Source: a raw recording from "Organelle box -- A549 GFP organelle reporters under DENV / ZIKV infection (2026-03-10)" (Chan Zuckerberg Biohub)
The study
Live A549 human lung adenocarcinoma cells, each well carrying one GFP-tagged organelle marker (NPM1, H2BC21, ACTB, SLC3A2 or G3BP1), were imaged in 3D every 6 h on a spinning-disk confocal. There were four conditions: two uninfected wells, one Dengue-virus well and one Zika-virus well. The collection allows organelle reporters to be compared with and without infection.

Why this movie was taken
It is one uninfected control field (well A4) among many fields with this marker (31 uninfected, 16 Dengue, 16 Zika); it was not chosen for what it shows and may be uneventful. Left: GFP-tagged SLC3A2, a plasma membrane marker, as a maximum projection that may not span the whole cell depth, shown with gamma 0.7 and fixed contrast; the brightest parts can saturate. Right: label-free phase of the same field, one plane. Scale 0.353 µm per pixel. Only 4 frames, at 0, 6, 12 and 18 h after the first frame; cells can move, divide or detach unseen between them. Filming began a few hours after virus was added to the infected wells; this well received none. Bleaching, drift and focus are uncorrected.

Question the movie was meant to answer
Without virus, what do cell number, shape, contacts and the SLC3A2 signal look like over 18 h, as a baseline for the infected wells?

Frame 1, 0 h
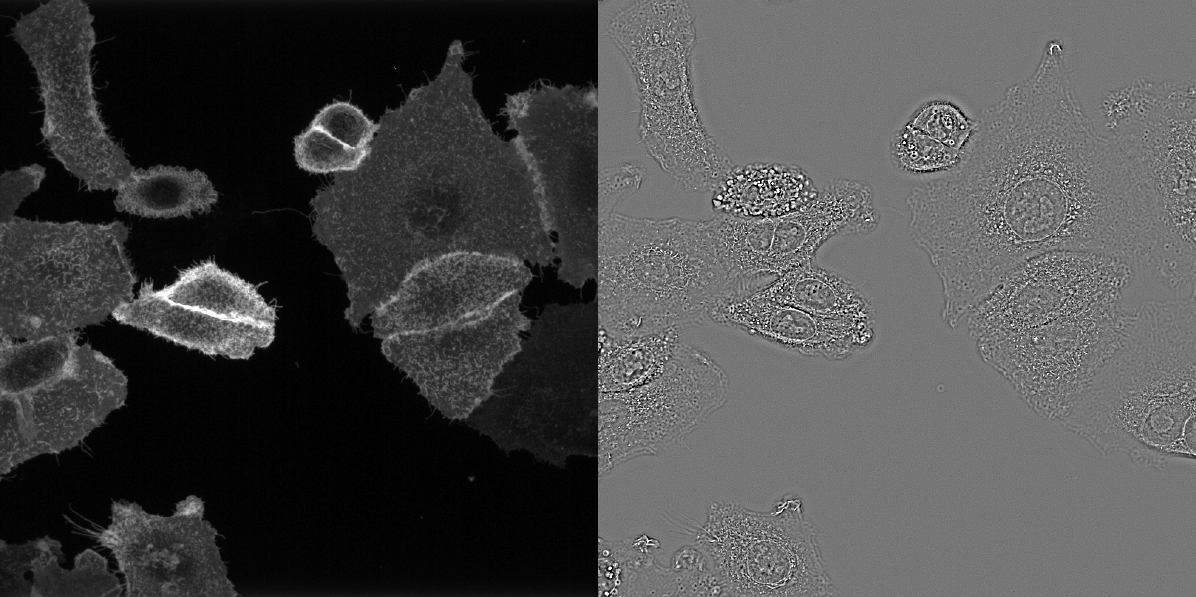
A549 cells, a line from human lung adenocarcinoma, carry GFP on SLC3A2 (CD98hc), so the reporter outlines their surface. In other work, this glycoprotein brings amino acid transporters such as LAT1 to the plasma membrane and binds β1 integrins, linking nutrient uptake to adhesion. Without virus, this well tests how far ordinary spreading, migration, division and death alter cell shape and signal over 18 h.

The culture is sparse, and most cells are adherent and well spread, with clear nuclei in phase. SLC3A2 coats their surfaces and picks out short, curved microvillus-like ridges and thin fibres at the edges. Closely paired cells share a bright line where two membranes stand edge-on, so projected membrane adds up there; extra SLC3A2 at the contact is possible but not shown. The small, compact pair is probably recently divided sisters, though no division was seen.

Reporter levels vary: broad, flat cells are dim and compact ones bright, through geometry, expression or both. One spread cell or pair, visible in phase above the brightest pair, has almost no GFP, so cell counts need phase. Beside it, an oval cell bears small round blebs and dense granules, suggesting stress or early death; incomplete spreading is an alternative. Even uninfected wells can thus contain abnormal-looking cells.

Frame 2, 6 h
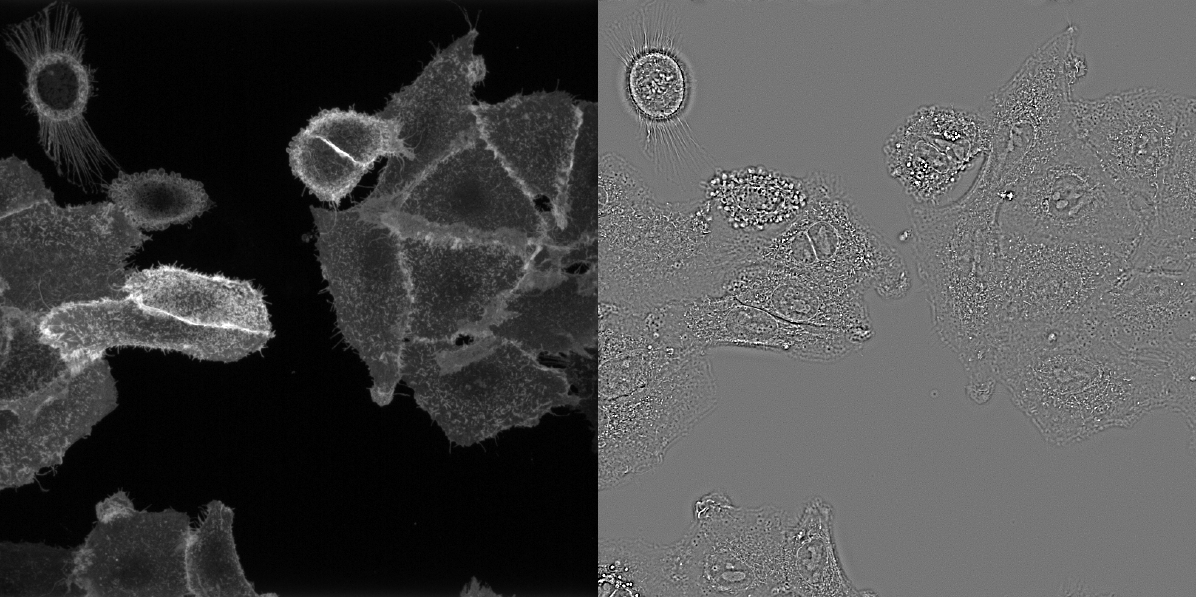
Without virus, the cells are still growing, moving and remaking contacts. The long cell at the upper left has probably rounded for mitosis: a compact body now sits where it lay, its nuclear outline and nucleoli gone, with retraction fibres fanning out along its old long axis, still tethering it to former adhesion sites. No chromosomes are resolved, so detachment remains possible.

Where one broad, dim cell with an unusually large nucleus, about 22 µm across, dominated the right-hand group, three cells with smaller nuclei now meet along SLC3A2-bright borders. Two of them seem to share a narrow neck, as incompletely separated sisters would. Division is therefore likely, but a neighbour moving in could supply a cell; six hours hide the order.

The compact pair has spread yet kept its shared border, fitting daughters re-flattening after division. The brightest pair has also stayed joined while one partner stretched toward its neighbours. That partner covers nearly twice its former area without dimming, so spreading alone does not explain why it is the fainter of the two.

The oval cell remains attached and blebbed, which weakens the earlier suggestion of early death; the spreading pair now has a similar scalloped rim. The GFP-poor cell or pair, with two nuclei pressed together, is still almost unlabelled, suggesting stably low expression.

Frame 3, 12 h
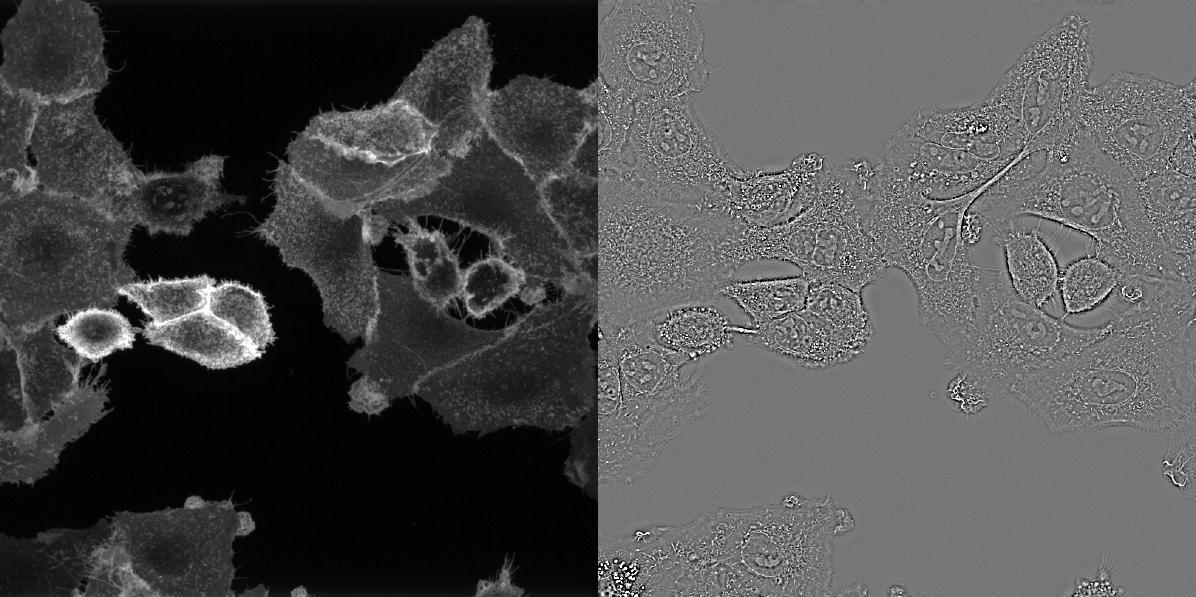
The uninfected cells are proliferating. The brightest pair has become four similarly bright, smaller cells, three packed around a junction and one linked to them by a thin strand. High SLC3A2 expression acts as a lineage tag here, so both partners probably divided; the strand could be a late intercellular bridge or a retraction fibre.

In the right-hand group, two small, compact cells now lie side by side in a gap where a flat cell was, tethered to their neighbours by fibres. They are probably new daughters still re-spreading. Nearby, a phase-dense, branched strand about 40 µm long runs between the two cells that shared a neck at 6 h. It may be a drawn-out link between sisters, though a trailing tail or a tensed cell edge would look similar.

The once-compact pair has spread and become unequal: one partner is bright and ruffled, the other smooth and dimmer.

Flat, nucleated cells occupy the place of the rounded upper-left cell, favouring mitosis over detachment, though neighbours could have moved in. The oval cell has lost most of its blebs and extended protrusions, so its earlier appearance was probably incomplete spreading rather than early death. The GFP-poor cell or pair, still almost unlabelled and still with two nuclei side by side, now appears in phase to bridge the two groups across a gap that SLC3A2 shows as empty.

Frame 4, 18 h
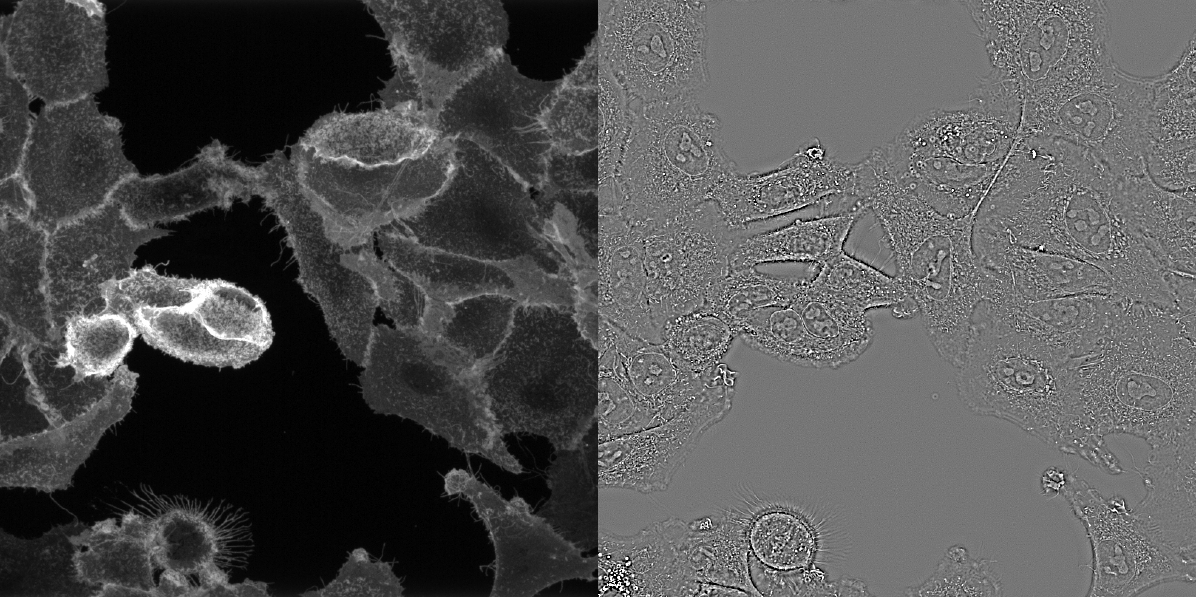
Growth and contact-making continue without virus. In the lower group, a cell has rounded up where a flat, nucleated one lay at 12 h. It is a phase-sharp sphere without a visible nuclear outline, with a halo of SLC3A2-coated retraction fibres, as expected when a mitotic cell loosens its adhesions but stays tethered. Chromosomes are not resolved, so mitosis is probable rather than shown.

The two compact cells on the right have flattened and lengthened, and the gap around them has largely closed, supporting re-spreading daughters. The strand beside them persists, thinner and longer, so its two cells may remain linked as they move apart. The once-blebbed oval cell now stretches across to touch the right-hand group, which argues further against early death.

The high-SLC3A2 family remains four cells, all still bright: the outlying one has drawn up against the cluster, while the upper one has pushed out a thin margin toward its dimmer neighbours. In the nearly unlabelled space above them, phase now shows two elongated cells with one nucleus each. Two nuclei were already present there at 12 h, so a pair may simply have separated; division of a binucleate cell is possible, but the nuclear count gives no evidence for it. Persistent high and low levels among neighbours suggest stable expression differences, a baseline for reading infected wells.

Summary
A549 cells hold SLC3A2 at their surface, where in other work it supports amino acid import and integrin adhesion [PMC10562705]. Here the marker outlines cells that repeatedly spread, round up, probably divide and rejoin neighbours. At 0 h the culture was sparse, with flat cells and a compact, probably recently divided pair. By 6 h a cell at the upper left had rounded up, tethered by retraction fibres, and three smaller-nucleated cells filled the region of one broad cell on the right. By 12 h flat cells occupied the rounded cell's place, the brightest pair had become four, two compact cells lay in a gap on the right, and a nearly unlabelled cell or pair bridged the left and right groups. By 18 h the two compact cells had flattened, a labelled cell also spanned the groups, and another cell had rounded in the lower group. Together these changes fit proliferation with mitotic rounding and re-spreading, plus migration. No division was caught directly, because six hours separate the frames.

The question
The movie answers partly. Without virus, visible nuclei rise from roughly 19 to 30 and labelled cells spread from about 40% to 60% of the field. The clearest increase is two high-SLC3A2 cells becoming four between 6 and 12 h; migration across the field edge prevents a true growth rate. Two other uninfected fields, one from each well, fill in similarly (about 31 to 54% and 37 to 60%) and also contain rounded cells. Shapes change reversibly: rounded or compact cells at 0, 6 and 12 h are followed by flatter ones, while the cell rounded at 18 h has no later frame. Contacts increase, and the two groups are joined by 12 h in phase and by 18 h in SLC3A2. SLC3A2 stays at surfaces and borders, varying strongly between cells; typical signal over labelled area changes little, though saturation, projection and uncorrected bleaching limit intensity comparisons. I saw no clear death. Three fields cannot set the baseline's range.

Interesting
1. The compact pair was closer in brightness at 6 h, with the lower partner slightly ahead. By 12 and 18 h the upper partner is nearly twice as bright and ruffled, the lower smooth and dimmer, although both spread. If they kept their places, that reversal argues against fixed unequal inheritance; I favour geometry or overlap, moderately, since the projection may miss the tops of tall cells. Summing GFP per cell through the full 3D stack, alongside a neutral membrane dye, would test it.

2. The nearly unlabelled cell or pair survives: two nuclei lie pressed together through 12 h, then sit in two elongated cells at 18 h. Separating sisters and a dividing binucleate cell both fit. Persistently low reporter is fairly certain; silencing, tag loss or an unedited cell is unresolved. Antibody staining for total SLC3A2 plus genotyping of sorted cells would separate the causes of low signal; filming every few minutes would settle the division.

3. Retraction fibres cluster along the old long axis at 6 h but fan around much of the exposed side at 18 h. They may preserve the earlier adhesion pattern. In other cells, edge retraction correlates with the spindle axis [PMC4910015], yet other work found spindle movements apparently independent of retraction fibres [PMC7521479]. The pattern is clear, its role speculative. Imaging every few minutes with a DNA dye, on micropatterns, could test it.

